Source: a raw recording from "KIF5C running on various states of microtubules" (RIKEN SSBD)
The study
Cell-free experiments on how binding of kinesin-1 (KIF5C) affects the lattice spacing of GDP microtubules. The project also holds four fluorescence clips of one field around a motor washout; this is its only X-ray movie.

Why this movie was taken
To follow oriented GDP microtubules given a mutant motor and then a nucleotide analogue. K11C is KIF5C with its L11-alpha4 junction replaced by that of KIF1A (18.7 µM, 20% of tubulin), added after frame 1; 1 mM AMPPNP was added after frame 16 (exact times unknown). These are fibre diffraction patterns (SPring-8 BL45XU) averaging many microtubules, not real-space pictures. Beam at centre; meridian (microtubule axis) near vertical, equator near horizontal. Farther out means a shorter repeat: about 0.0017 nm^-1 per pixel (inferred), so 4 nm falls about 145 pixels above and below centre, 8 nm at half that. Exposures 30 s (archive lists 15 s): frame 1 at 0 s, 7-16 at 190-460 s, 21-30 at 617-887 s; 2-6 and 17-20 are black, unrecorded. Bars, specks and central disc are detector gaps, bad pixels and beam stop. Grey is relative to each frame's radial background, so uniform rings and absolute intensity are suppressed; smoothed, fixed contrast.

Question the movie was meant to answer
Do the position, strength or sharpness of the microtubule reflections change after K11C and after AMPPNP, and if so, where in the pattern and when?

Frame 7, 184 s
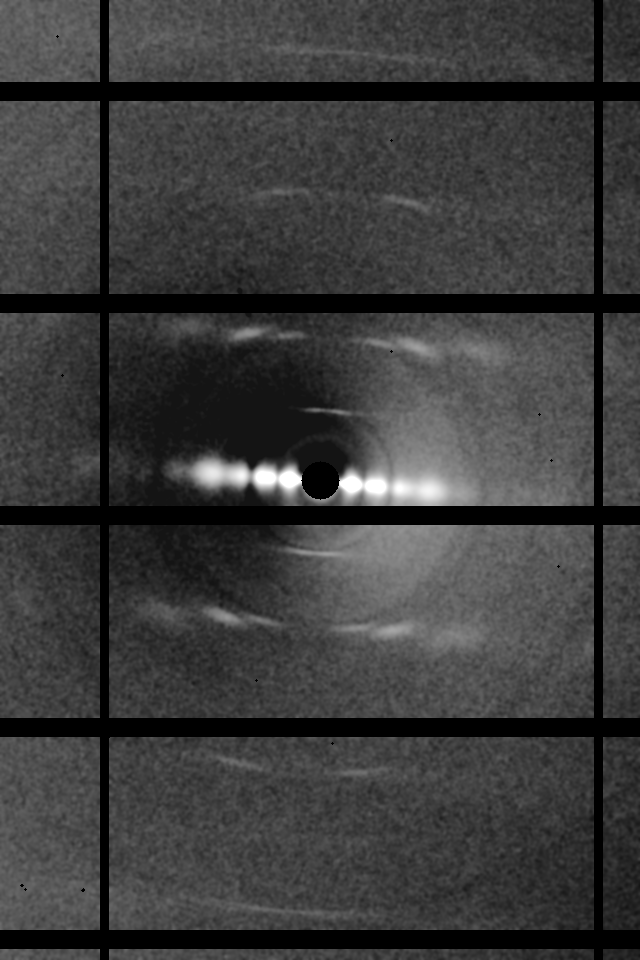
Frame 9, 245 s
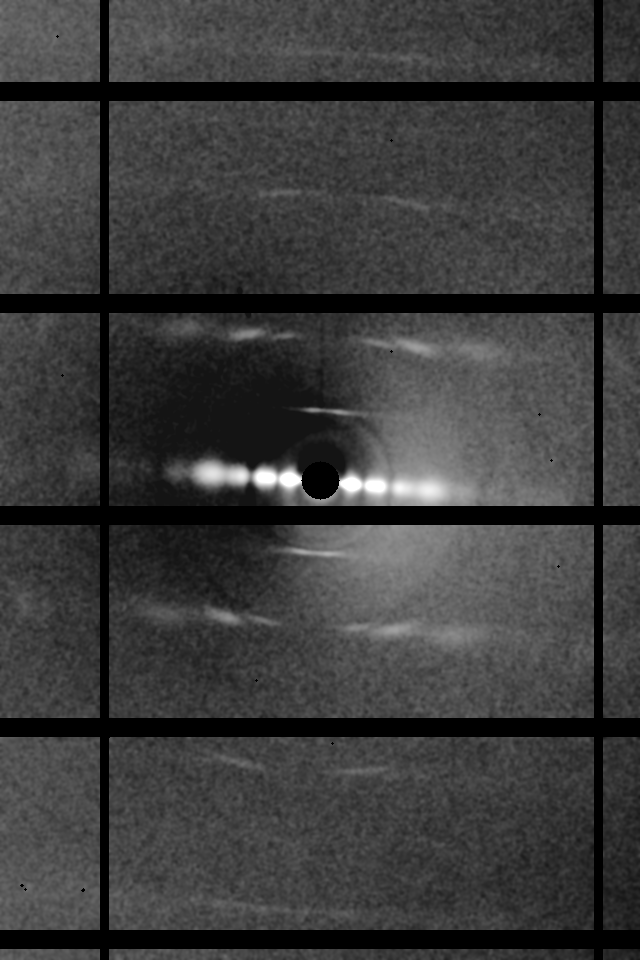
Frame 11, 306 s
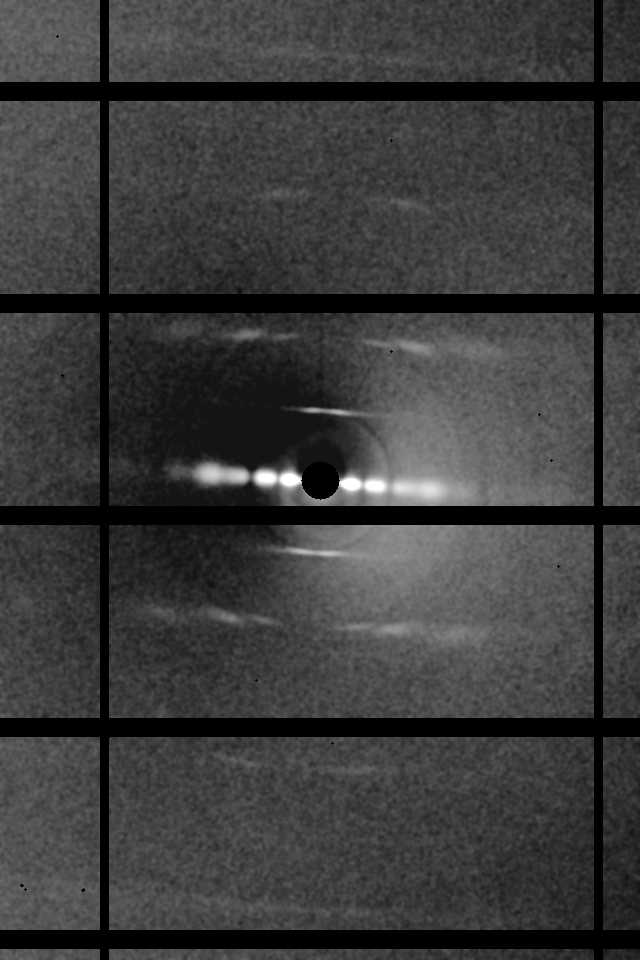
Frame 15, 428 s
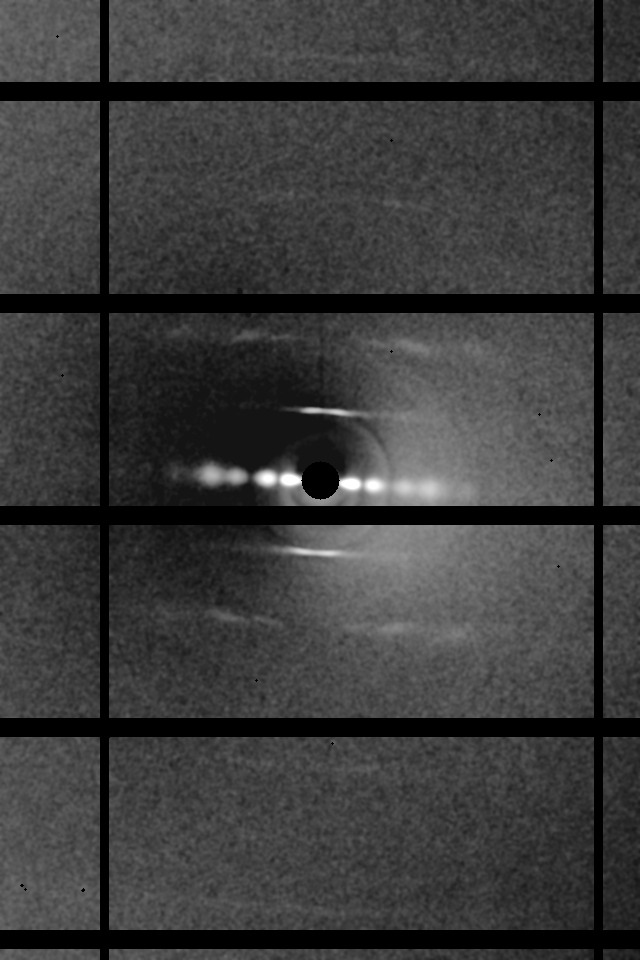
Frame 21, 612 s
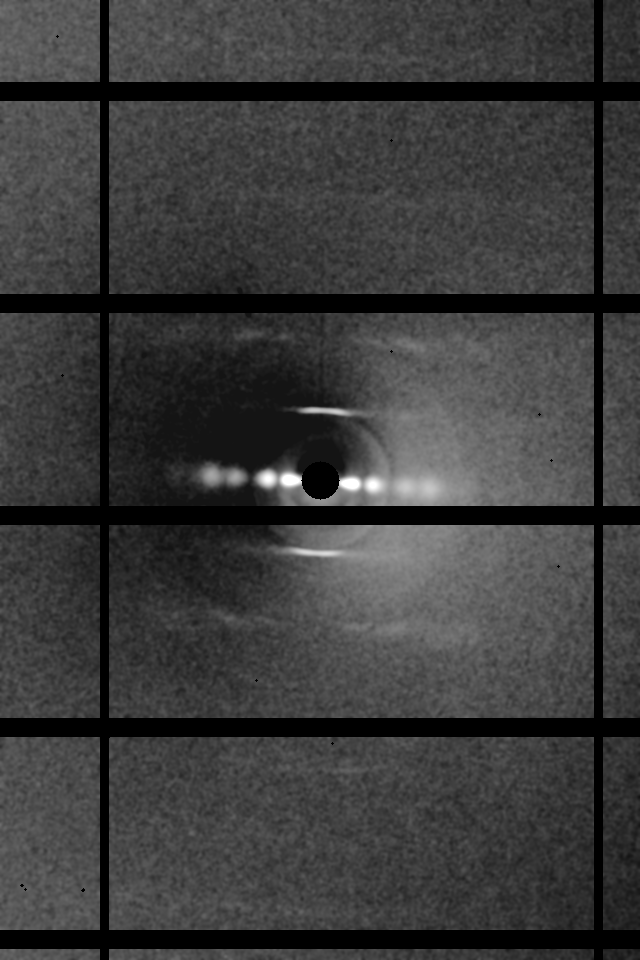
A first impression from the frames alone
The GDP lattice stretches slowly and as a whole at low K11C stoichiometry, in step with a brightening motor line. Seen: between 184 and about 370-460 s, before AMPPNP, the 8-nm line more than doubles in brightness over background while all axial lines move inward together by about 0.9%. Each stays a single line. The outermost equatorial maximum does not move, so the pattern was not rescaled. Established: kinesin-1 without nucleotide is reported to expand GDP microtubules and to prefer expanded ones. Inference: motor was supplied for only about a fifth of the dimers. Whole-line shifts of this size therefore suggest that stretch spreads to unoccupied dimers and may recruit more motor. A stretched lattice could also add 8-nm intensity by making α- and β-tubulin less alike, so the brightness is not a pure count of bound motors.

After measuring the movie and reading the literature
Kinesin slowly stretches microtubules about one percent
In one X-ray series, adding a kinesin mutant was followed by a lengthening of the microtubule repeat by about 0.9% over a few minutes while the kinesin signal brightened, and after a nucleotide analogue most of the stretch seen along the fibre axis was lost, much as the field already reports.

The needed controls are missing: one specimen, no motor-free exposure, no titration, no bound fraction. With that limit, a kinesin-1 mutant, K11C, given to aligned GDP microtubules at a nominal one motor per five tubulin dimers is followed by a real lengthening of the axial repeat. Four of four axial orders move inward by 0.74-0.94% between frames 7-8 and 14-16; on the meridian, 8 of 8 frames from 9 to 16 lie inward at both 8 and 1.3 nm, on both sides of the beam. The outer equator does not move inward. Rotation and arc spread do not explain it, and background division and contrast scaling should alter brightness, not position.

The likeliest cause is kinesin binding, inferred rather than shown. The nearest paper I opened says that KIF5C expands GDP microtubules by about 1% and that AMPPNP or ADP compacts them at once, citing two 2018 papers, one probably the source. Here the meridional shift is largely lost after AMPPNP, in 10 of 10 frames at both 8 and 1.3 nm, under continued exposure, which argues against radiation. The weak 2-nm and outer 4-nm lines do not show this clearly.

The rest of the reading is weaker. "In step" overstates coupling: brightness and shift correlate at -0.99, but time and the fading 4-nm line do nearly as well, and frame-to-frame changes give only -0.53 to -0.63. The motor line is already well developed at frame 7 with little stretch. "As a whole" is not shown: the outer 4-nm line shifts late, and the 1.3-nm line is broader in 3 of 3 middle frames than a single line of constant width should be, though disorder could also broaden it. The 8-nm brightness is probably not mainly a result of stretch, because the two separate at frame 7 and after AMPPNP, but the grey scale is not linear and an expanded lattice can show this line without motor.

One observation limits the mixture models. The 8-nm line, which reports motor-bearing stretches, starts near the compact position and moves with the tubulin lines. So decorated lattice was not fully expanded from the start; gradual stretch and delayed switching both remain. Spread to empty dimers rests on arithmetic: 20% occupancy times 2-2.9% gives 0.4-0.6%, below the measured 0.9% (inputs), and fails if occupancy was higher. Recruitment is untested.

Expansion and reversal are already known. What may be left is the slow course at low motor, and the unopened source paper may contain it.

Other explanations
1. Radiation or ageing: fading tracks the shift (r 0.95) and no control exists, but the meridional shift reverses in 10 of 10 later frames. Probability 0.07; may explain the fading.
2. Geometry: pattern rotates about 1 degree by frame 16, but result is the same with fixed rotation and in narrow strips. The midpoint of the 1.3-nm pair drifts irregularly from about 2 to 3-4 px, so a small out-of-plane tilt is possible; tilt moves axial lines outward (established geometry), the wrong sign for the stretch, but it could contribute to the later outward move. Probability 0.03 for the stretch; accuracy about 0.1-0.2%.
3. Strictly local stretch of occupied dimers: possible if effective occupancy is well above 20%. Probability 0.35.
4. Two populations with motor-bearing stretches fully expanded from the start: tubulin line shapes allow a mixture, but the 8-nm line should then never move; it moves with the 1.3-nm line (fraction of own shift differs by 0.03 +/- 0.04 SD over frames 9-13). Probability 0.1.
5. Delayed all-or-none switching of already decorated microtubules: fits the moving 8-nm line and the 1.3-nm broadening as well as graded stretch does. Not excluded; about as likely as graded stretch.
6. Slow motor delivery or nucleotide release instead of recruitment: time constants about 250 s (brightness) and 170-220 s (shift), errors 50-100 s, cannot separate them. Roughly even.

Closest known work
Nearest paper opened: PMC9998277 (Liu & Shima 2023). Same: KIF5C expands GDP microtubules by about 1%, fast compaction in AMPPNP, positive feedback (stated from Shima 2018 and Peet 2018). Differs: fluorescence, no diffraction, no K11C. Left as possibly new: only the minutes-long course at a nominal 20% motor, with the 8-nm line moving alongside the tubulin lines.
PMC10022682 (opened): review; kinesin-1 writes a semi-expanded state, evidence needs high decoration.
PMC10049219 (opened): fibre diffraction; 8-nm line appears on expansion without motor, GDP to GMPCPP 8.12 to 8.36 nm; no kinesin.
PMC13095656 (opened): expanded axonal GDP microtubules; background.
PMC6279379 (Shima 2018) and PMC5937683 (Peet 2018): not open; known only through the papers above. PMC4426485 and PMC3144414: not open.

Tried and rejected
Fixed windows without rotation correction gave unequal diagonals (1.8% v 0.1% at 4 nm), due to about 1 degree of rotation, removed in a check. Two-state v moving-line fits did not discriminate; simulated widths lean towards mixing (assumed noise 0.75 grey; fit residuals were slightly larger, 0.5-0.9). Arc spread tested in narrow strips: not the cause. Brightness as occupancy rejected: asinh scale unknown. A lag of stretch behind binding depends on that scale, so not claimed. Processing: each frame is divided by its radial background, smoothed and asinh-scaled. This can change amplitudes and hide uniform rings, but should not move 4 orders inward on both sides while leaving the equator (inference); the pattern also averages many microtubules, so it cannot show what any one of them did.

